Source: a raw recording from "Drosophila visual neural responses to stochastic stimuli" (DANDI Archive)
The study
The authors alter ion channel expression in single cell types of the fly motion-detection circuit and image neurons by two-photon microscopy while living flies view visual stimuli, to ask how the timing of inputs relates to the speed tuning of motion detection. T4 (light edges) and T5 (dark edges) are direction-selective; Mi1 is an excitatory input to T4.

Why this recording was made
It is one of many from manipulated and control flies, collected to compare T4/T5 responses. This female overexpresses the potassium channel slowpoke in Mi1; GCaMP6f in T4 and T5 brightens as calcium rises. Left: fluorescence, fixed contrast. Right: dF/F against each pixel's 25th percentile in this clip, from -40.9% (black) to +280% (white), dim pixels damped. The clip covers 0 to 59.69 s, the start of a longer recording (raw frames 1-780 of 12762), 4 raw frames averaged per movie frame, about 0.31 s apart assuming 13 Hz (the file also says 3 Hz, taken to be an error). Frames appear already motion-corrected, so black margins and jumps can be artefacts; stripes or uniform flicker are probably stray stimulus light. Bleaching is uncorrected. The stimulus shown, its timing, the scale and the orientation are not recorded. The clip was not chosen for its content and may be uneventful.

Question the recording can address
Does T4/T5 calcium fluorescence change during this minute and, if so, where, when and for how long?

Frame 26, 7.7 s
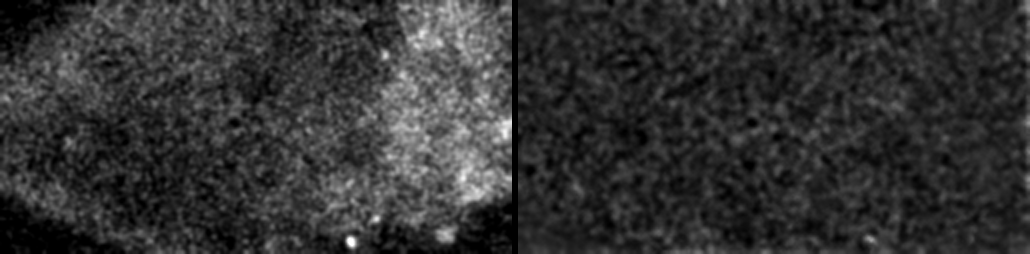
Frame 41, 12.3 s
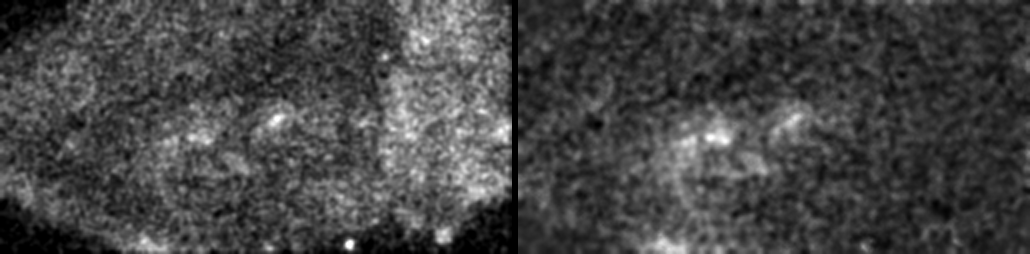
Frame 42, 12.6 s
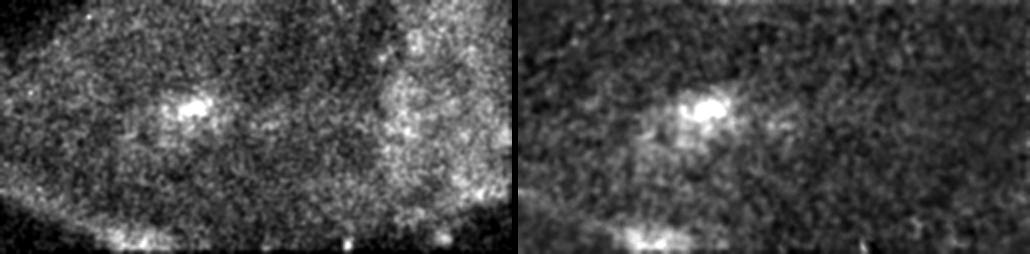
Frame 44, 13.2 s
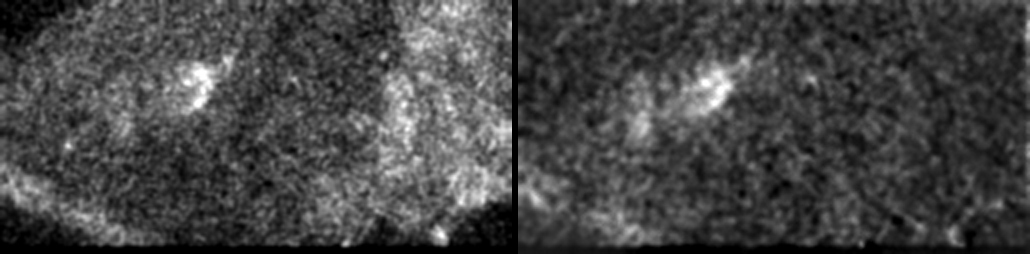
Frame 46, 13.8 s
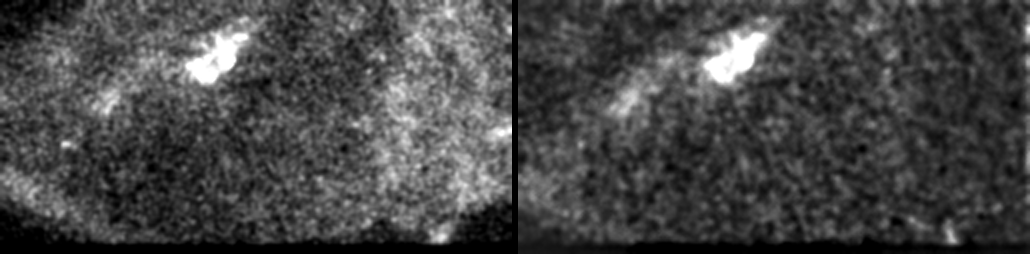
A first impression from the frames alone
The two converging bands seem to divide their activity by sweep number, perhaps by edge polarity. Seen: the upper band is clearly bright in sweeps two (24.9 s) and four (45.8 to 46.8 s). The lower band and adjoining edge are bright in sweeps one (12.6 to 13.5 s) and three (33.8 s), and only weakly active in two and four. Each pair contains both directions, so direction alone does not explain the bias. Background light rises around the odd sweeps and falls around the even ones. Established: T4 dendrites in the medulla and T5 dendrites in the lobula are anatomically separate, with terminals in the lobula plate. Inference: the lower band may hold T4 dendrites, the upper band T5 dendrites, and the dimmer neuropil between them terminals. If so, this movie may partly separate the two cell types. The opening upper-band rise could then be a response to darkening at stimulus start, which is a guess.

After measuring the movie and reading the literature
Two fly motion layers favour light or dark
In one fly, one band of motion-sensing nerve fibres brightened clearly only in the two sweeps during which background light fell, while a second band brightened more in the two sweeps during which it rose, as expected if they hold the branches of dark-edge (T5) and light-edge (T4) cells, although no stimulus log or anatomy could check this.

The decisive tests could not be run. No stimulus log, anatomical stack or single-cell-type line is available, and only the first minute is here. Edge polarity and the names of the bands are therefore inferred.

T4 dendrites lie in the medulla and prefer brightening; T5 dendrites lie in the lobula and prefer darkening. In this clip the upper band prefers even sweeps in 2 of 2 and the lower band odd sweeps in 2 of 2. With baselines before and after each sweep, the upper band rose by 19.1, 89.5, 6.8 and 121.6 raw units, the lower by 92.5, 38.0, 72.6 and 27.5. The sign holds with or without background subtraction and after re-registration (upper index -0.57 to -0.86, lower +0.27 to +0.68).

The two bands are not equally selective. The lower band's even-sweep responses exceed the quiet-window maximum of 20.4, and it has further rises at 10.2, 16.3, 36.9 and 58.2 s. The upper band has a small response in sweep one. An earlier figure of +0.65 for the lower band depended on a poor baseline. So the upper band is close to even-only, while the lower is merely biased.

Direction does not explain the bias: activity runs in opposite orders within each pair. Background outside tissue rises through odd sweeps and falls through even ones and outlasts the main tissue responses, so it is probably screen light, which would make odd sweeps light edges. Clipping compresses these steps. The bands' correlations with background change, -0.54 (p = 0.058) and 0.23 (p = 0.32), do not reach significance.

In-plane motion, saturation and averaging do not create opposite preferences; axial movement is untested. The opening upper-band rise meets a small background rise, not a fall, so the darkening guess is unsupported.

The full split repeats in 0 of 5 other movies, where both bands were not in view. In rec_15982191, one outer band rose by 136, 6, 143 and 5 units, but terminals in that plane behaved alike. rec_15982816 is ambiguous. The alternating background appears in all five.

T4 and T5 polarity selectivity is established. The nearest opened paper, PMC5737883, already images T4 and T5 dendrites together and separates them by region. Another T4/T5 study starts sessions with light and dark edges to choose regions (PMC13211874). The source paper could not be read. What remains is practical: this plane probably separates T4 and T5 dendrites, the T5 side more cleanly.

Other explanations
- Direction tuning instead of polarity, about 3%: each pair holds both directions.
- Stray light or subtraction artefact, about 2%: the split survives with no background subtraction. Steps are about 10 units, partly compressed by clipping.
- Motion or focus artefact, about 3%: the split survives re-registration; in-plane shifts in sweeps 3 and 4 were under 0.8 px. Axial movement was not testable.
- Chance or receptive-field position with four sweeps, about 8%: p = 0.058 and 0.32.
- Lower band is not T4 alone, or mixes in other processes or out-of-focus signal, about 4%: fits its even-sweep responses and extra peaks.
- Opening rise as a response to darkening: cannot tell; the background does not fall then.
- Processing as the source: 4-frame averaging, 1 px smoothing and the display range could blur or compress responses but act alike on both bands; under 0.3% of band pixels saturate. dF/F display was not used for the numbers. The excerpt is the opening minute only, which limits repeats to two per polarity.

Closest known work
Nearest: PMC5737883 (opened). Same: T4 dendrites in medulla and T5 dendrites in lobula imaged in one two-photon field and separated by region. Differs: GCaMP6m in the upward subtype, reverse-phi stimuli, no Mi1 manipulation.
Also opened: PMC7069908, a review of Maisak et al. 2013, with T4 responding to ON edges and T5 to OFF edges using single-type drivers; PMC5582866, dendrite locations and polarity; PMC13211874, T4/T5 sessions starting with ON and OFF edges in four directions; PMC8371135, T5 dendrites recorded in lobula.
Left as new: only that this particular opening minute appears to separate the two in one Mi1-slowpoke fly.

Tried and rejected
- My first lower-band index (+0.65) and near-null reading of its even-sweep response: replaced after local baselines.
- Explaining the upper 14.2 s peak by an x-shift: rejected, it survives registration.
- Automatic dark masks fell on registration margins in two movies; replaced by hand-placed regions.
- Searched five other movies for a dark-only outer band: none.
- rec_15983107 edge line (+245, +147, +1162, +344, with motion) and rec_15982953 fibres (+283, +174, +223, +183) respond in both polarities; rec_15982480 terminals too (+96, +73, +77, +31). Not counted as dendrite bands.
- Source paper could not be opened.

